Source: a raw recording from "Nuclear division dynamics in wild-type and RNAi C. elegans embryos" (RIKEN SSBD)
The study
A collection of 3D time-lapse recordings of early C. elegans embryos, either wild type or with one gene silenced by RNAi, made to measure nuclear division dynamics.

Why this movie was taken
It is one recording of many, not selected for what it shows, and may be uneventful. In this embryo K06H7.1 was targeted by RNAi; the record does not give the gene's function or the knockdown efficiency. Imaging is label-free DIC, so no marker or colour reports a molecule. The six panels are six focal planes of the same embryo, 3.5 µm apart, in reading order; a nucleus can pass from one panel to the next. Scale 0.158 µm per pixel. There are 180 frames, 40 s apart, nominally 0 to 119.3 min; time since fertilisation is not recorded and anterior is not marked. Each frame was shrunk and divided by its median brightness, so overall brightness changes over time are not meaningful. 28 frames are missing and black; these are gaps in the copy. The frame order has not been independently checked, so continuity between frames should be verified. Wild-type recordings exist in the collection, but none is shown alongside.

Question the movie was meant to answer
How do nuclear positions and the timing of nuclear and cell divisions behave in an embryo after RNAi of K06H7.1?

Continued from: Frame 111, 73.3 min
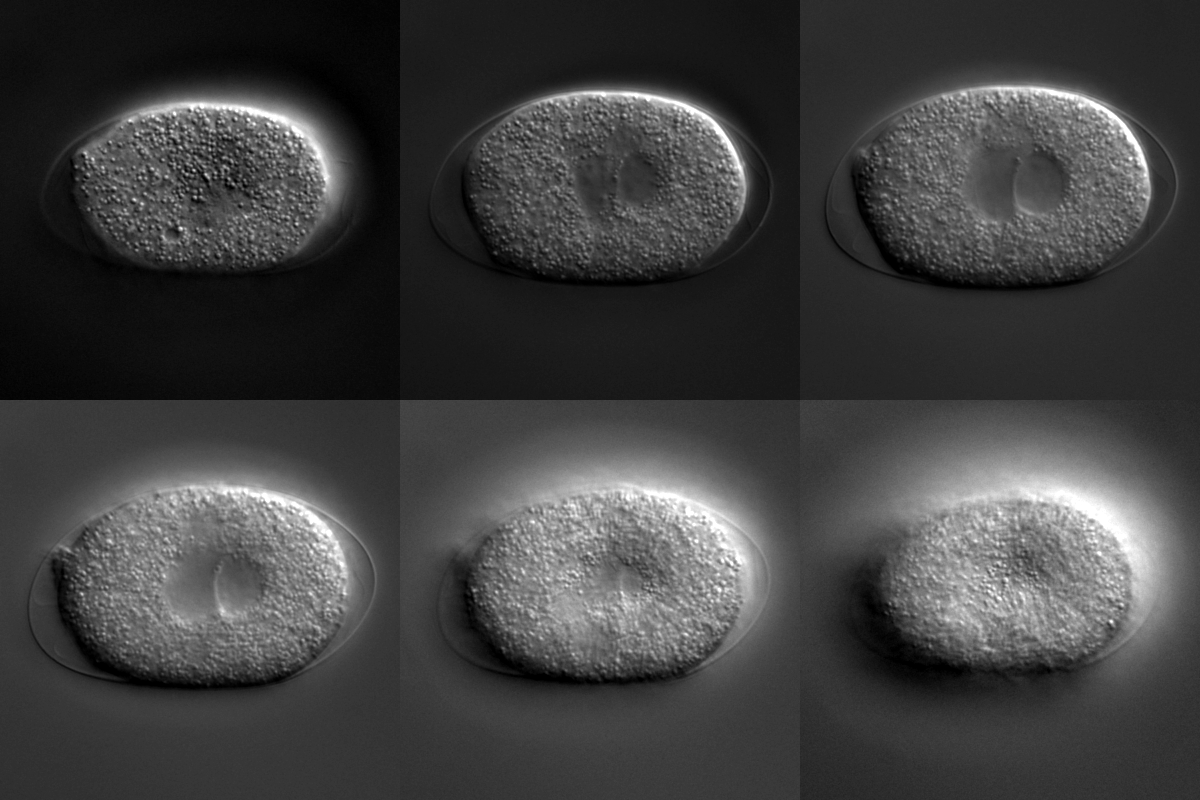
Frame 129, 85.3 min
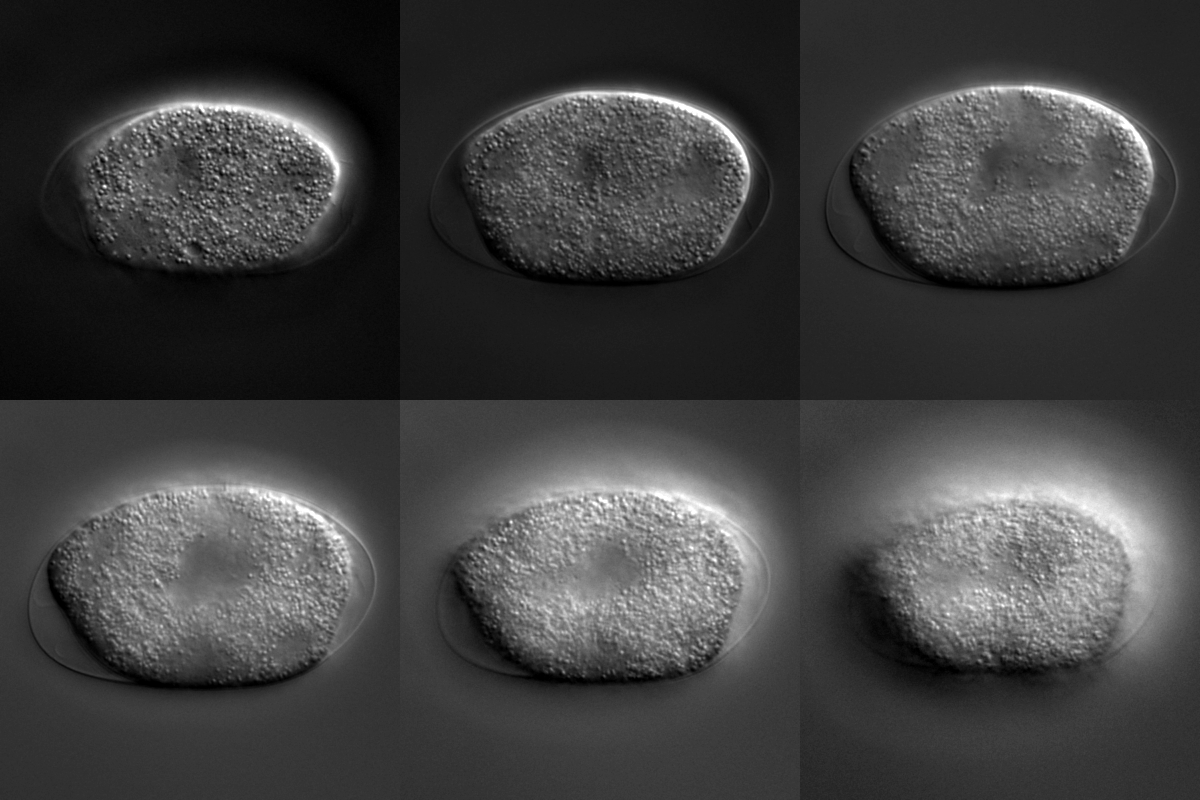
The embryo enters its third mitosis, still as one undivided cell. The large nucleus merges into branched granule-poor cytoplasm by 75.3 min, while the posterior nucleus keeps a crisp outline. By 77.3 min the sharp line between them is gone, so both envelopes have probably broken down, the posterior one slightly later. That is about 35 minutes after the previous apparent breakdown, much like the previous interval, so the cell-cycle oscillator runs on without cytokinesis.

The central clearing then shrinks, and by 85.3 min granule-poor patches lie near both ends and along both flanks. These are probably asters dispersing outward under dynein pulling; repeated centrosome duplication would explain their number, although poles and chromosomes remain unresolved.

The cortex stays smooth through 81.3 min, then becomes angular by 85.3 min. One flank flattens near both ends, dipping slightly inward anteriorly, and the embryo lengthens by a few percent. Actomyosin contractility is probably returning as mitosis ends, but no furrow crosses the cytoplasm, and missing frames hide the start of this change.

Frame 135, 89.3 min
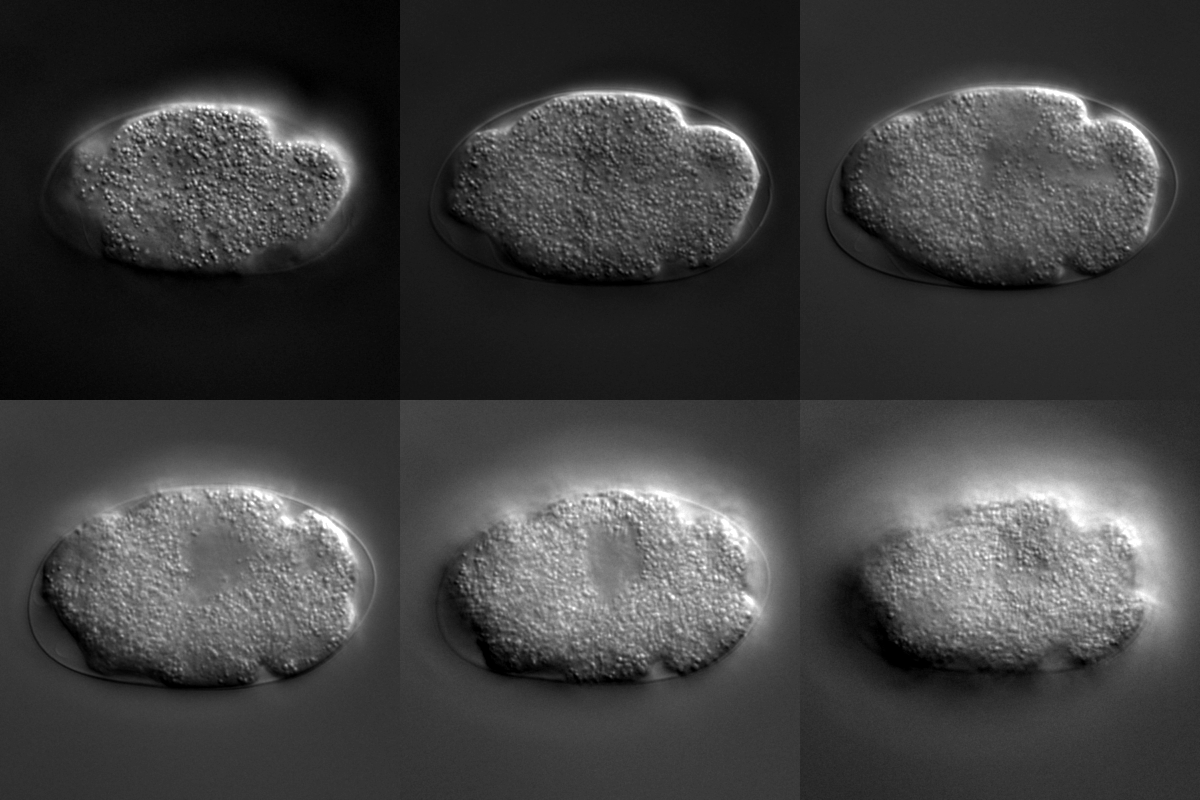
The embryo is probably leaving its third mitosis, with its cortex contracting at several sites. The change is slow at first: by 87.3 min a small protrusion has formed at the end with the wider eggshell gap, while the flank near the opposite end flattens. That flank indents by 88.0 min and is a sharp cleft by 89.3 min. A smaller notch cuts the facing flank, and dents appear near the other end.

The two facing clefts lie roughly between the central clearing and a granule-poor terminal region, where neighbouring asters could again focus RhoA and actomyosin. Several dents at once favour a multipolar arrangement, although diffuse contractility could also cause them. Granules still fill the space between the clefts, so no cell has separated. Flank squeezing probably explains the embryo's roughly 5% lengthening.

The central clearing narrows into an oval across the short axis in one deep plane, perhaps a condensing spindle remnant or a re-forming nucleus. Contraction lags apparent envelope breakdown by about 12 minutes, much longer than in the second mitosis, though breakdown timing is uncertain.

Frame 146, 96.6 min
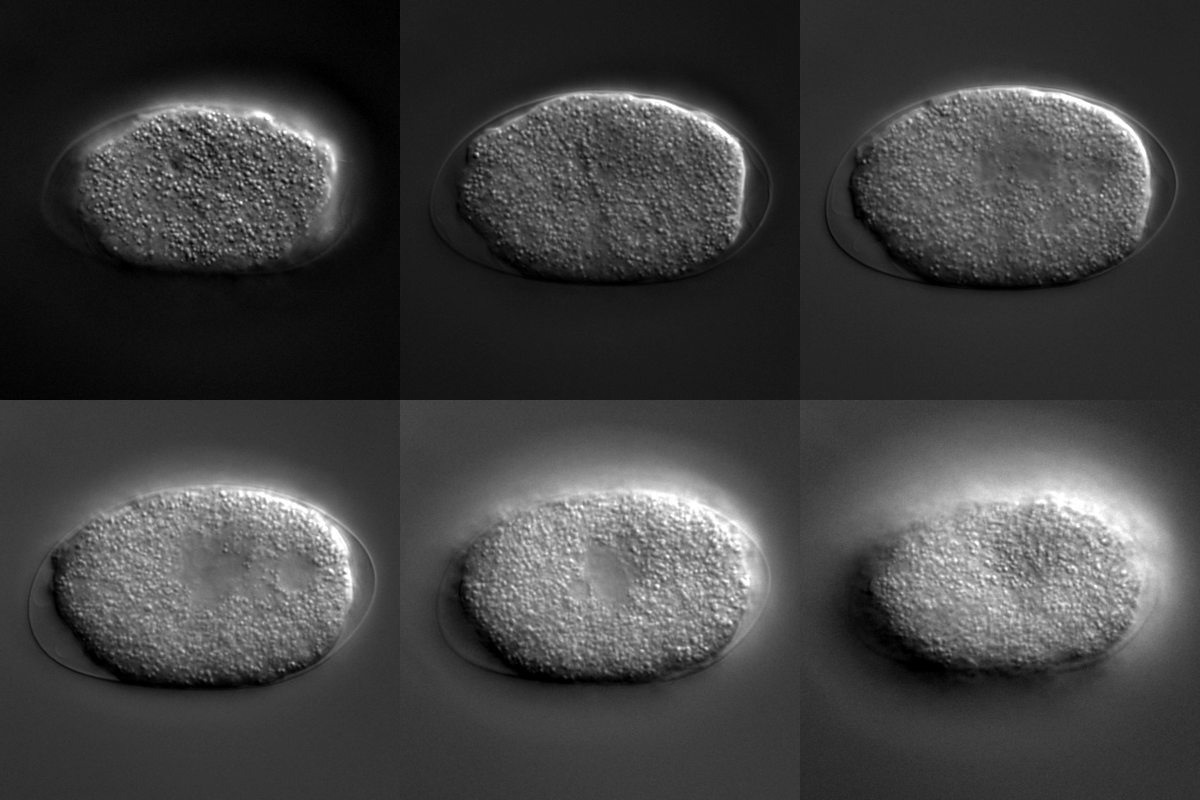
The embryo ends another contractile episode without dividing, and nuclei are probably re-forming in the shared cytoplasm. The paired clefts deepen until about 92.0 min, partly pinching off a posterior lobe in the upper planes, while another cleft cuts the flank near the anterior end from about 90.7 min. All open by about 94.0 min and are nearly smooth by 96.6 min, with the lobe merged back. As the flanks stop squeezing, the embryo shortens by about 5%. Falling RhoA–actomyosin activity at interphase entry, with no stable midzone to hold the furrows, would explain this recurring retreat.

A thin seam crosses part of the short axis in one upper plane, faint from about 92.0 min and longer by 96.6 min. It may be a fold or membrane left by a retreating cleft; it cannot be followed through the depth of the embryo, so it is not evidence of a new cell boundary.

The central clearing becomes shorter and more compact in a deep plane, favouring a re-forming nucleus over a spindle remnant. A second, small clearing near the former lobe could be another nucleus or a centrosome; neither envelope is sharp yet, some 20 minutes after apparent breakdown, so this mitosis has been much longer than the previous one.

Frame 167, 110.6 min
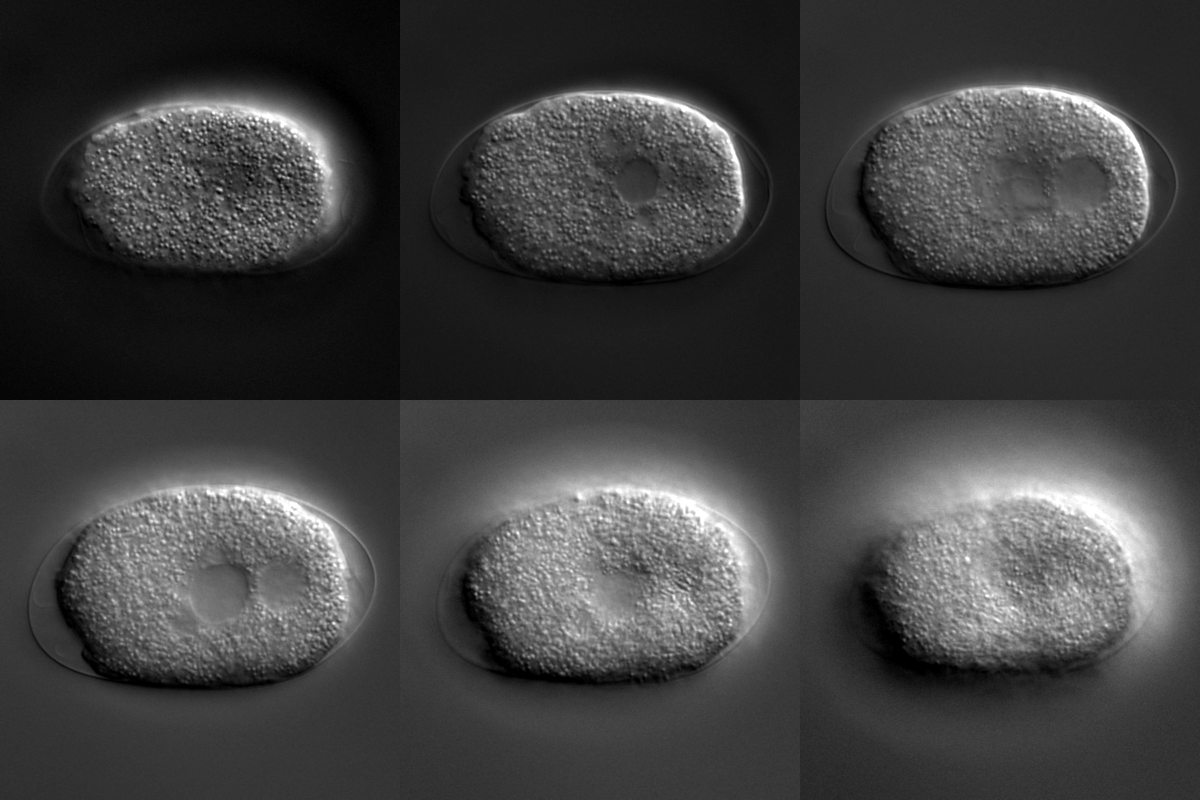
The embryo re-forms its nuclei after the third mitosis and enters a fourth interphase undivided, now with at least three nuclei. Both doubtful clearings prove to be nuclei: small round outlines are present by 98.6 min, and by 101.3 min the central one and the one near the former lobe are distinct. A third, above the central nucleus, is already outlined by about 99.3-100.0 min; it reaches one plane higher by 106.0 min and is sharp there by 110.6 min. All swell, as expected when nuclear import resumes. A much smaller round clearing lies just anterior to the central nucleus in a deeper plane from about 99 to 107 min, and small irregular outlines sit between the stacked nuclei; these may be micronuclei. Extra, unequal nuclei fit multipolar chromosome segregation, though chromatin is invisible.

The nucleus near the former lobe moves inward by about 5% of the embryo's length, probably drawn by dynein on asters, as in the previous cycle.

The thin seam is gone by about 101.3 min, as expected of a transient fold, and the cortical ruffles mostly smooth out. The nuclei re-formed about 22 minutes after the last apparent breakdown, against about 12 and 8 minutes in the first two mitoses. They have therefore had only about 12 minutes of interphase, and the next mitosis has not visibly begun.

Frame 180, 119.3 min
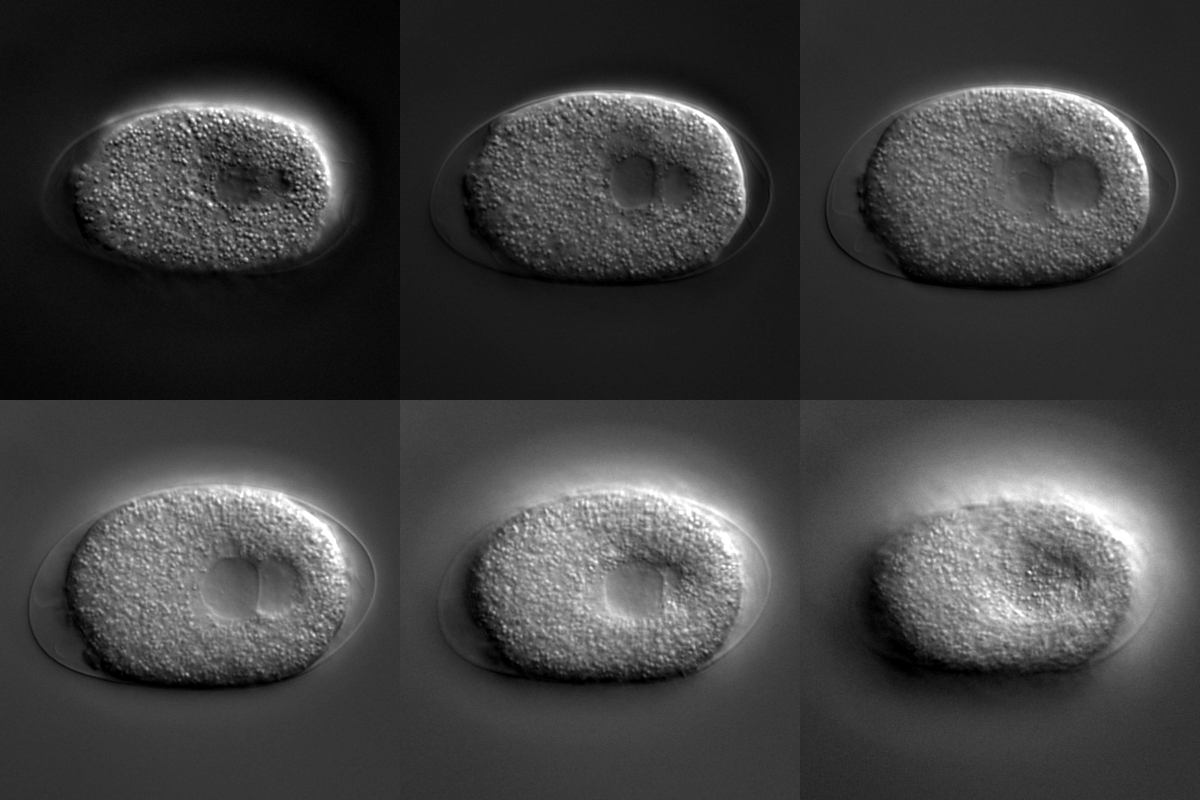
The embryo packs its nuclei into a tight cluster in its fourth interphase, and the recording ends with it still undivided. The nucleus from the former lobe and the central stack move toward each other by a few percent of the embryo's length. Their gap narrows by 116.6 min, and by 119.3 min they press together along nearly straight interfaces in several planes. Dynein pulling on shared asters probably gathers them, with nuclear swelling adding pressure. The upper nucleus looks larger, and the others now reach neighbouring planes. The small outlines between the stacked nuclei blur after 113.3 min, so micronuclei remain unproven. Unlike the earlier cluster, this one stays off-centre, toward the former lobe.

The cortex smooths and rounds, as before earlier mitoses, but the envelopes remain intact about 42 minutes after the last apparent breakdown. That exceeds the previous 34-35 minutes, so this cycle is longer. Interphase itself is not yet unusual: the nuclei re-formed about 21 minutes ago, against about 22 and 26 minutes in the two earlier interphases. The extra time was spent in the long third mitosis, which would fit a spindle checkpoint delay on a disorganised spindle; abnormal chromosome content or declining health could also contribute.

Three apparent mitoses without completed cytokinesis are strongly abnormal; attributing them to K06H7.1 still needs replicate RNAi embryos.

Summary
This embryo repeatedly cycles its nuclei without dividing its cytoplasm. Normally, microtubule asters position the nuclei, and the spindle then directs RhoA and actomyosin to build a furrow that seals. Here the zygote relaxes its pseudocleavage furrow (0-3.3 min), brings a small paternal pronucleus against a large maternal one (about 4.7 min) and apparently breaks down their envelopes by about 6.7 min. It leaves this mitosis undivided, with a nucleus re-formed by 18.0 min and at least two closely spaced nuclei distinct by 28.0 min. Apparent breakdowns follow at about 40-42 and 75-77 min.

The second mitosis brings several partial furrows, which regress by about 50 min. The cortex constricts and relaxes again at 51-57 min, and further clefts form and retreat at 88-97 min. Nuclei re-form each time, at least three by about 100 min, and gather before the second and third mitoses, probably through dynein acting on asters. At 119.3 min they form a tight, posteriorly offset cluster in one cytoplasm. The oscillator and cortical contractility therefore still work, while completing cytokinesis fails.

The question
The movie answers this partly. In this embryo, the pronuclei meet near mid-length (4.7 min), whereas wild-type recordings of the same collection show meeting in the posterior half, about 64% along in the one measured. Nuclei re-form posteriorly after the first mitosis, centre by 30.7 min, and pair centrally by 73.3 min; the final cluster stays off-centre. Apparent envelope breakdowns are about 34 and 35 minutes apart, about twice the 15-16 minutes between zygote and AB in two wild-type recordings. The three mitoses, from breakdown to a re-formed nucleus, last about 12, 8 and 22 minutes, against 6-7 in one wild type, and the interphases about 22, 26 and more than 21 minutes. No cell division is completed, whereas all four wild-type recordings cleave; the clefts at 45.3, 53.3 and 89.3 min all regress. Missing frames, unseen chromosomes and six coarse planes limit timing and nuclear counts. Without replicate RNAi embryos, temperature or knockdown efficiency, the defects cannot be assigned to K06H7.1.

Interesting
1. The first and third mitoses are long, and the first clearing never spreads into two well-separated asters. A weak or disorganised spindle that delays exit through the spindle checkpoint is plausible but untested. Live tubulin and histone markers, with and without MDF-2 depletion, would show whether the checkpoint causes the delay.

2. The cortex indents at several sites at once (43-47 and 88-92 min), between granule-poor regions, and the furrows then retreat. Centrosomes kept after failed division could form a multipolar spindle whose asters each direct furrowing. In zygotes with mutant centralspindlin protein CYK-4, furrows ingress partly and regress [PMC5627578], so a midzone or RhoA defect is one option; a missing bipolar spindle or a myosin or membrane defect is another. Imaging CYK-4, active RhoA and myosin with centrosomes would separate these. A second RNAi sequence or a rescue transgene would test whether K06H7.1 is responsible.

3. The nuclei pack until close interfaces form between them (73.3 and 119.3 min), yet remain separate. Aster pulling probably gathers them, and mutual pressure flattens them. The packing is certain, the force less so. Acute dynein inactivation or laser ablation of centrosomes during the approach should stop it; a membrane marker would also rule out a thin partition between them.

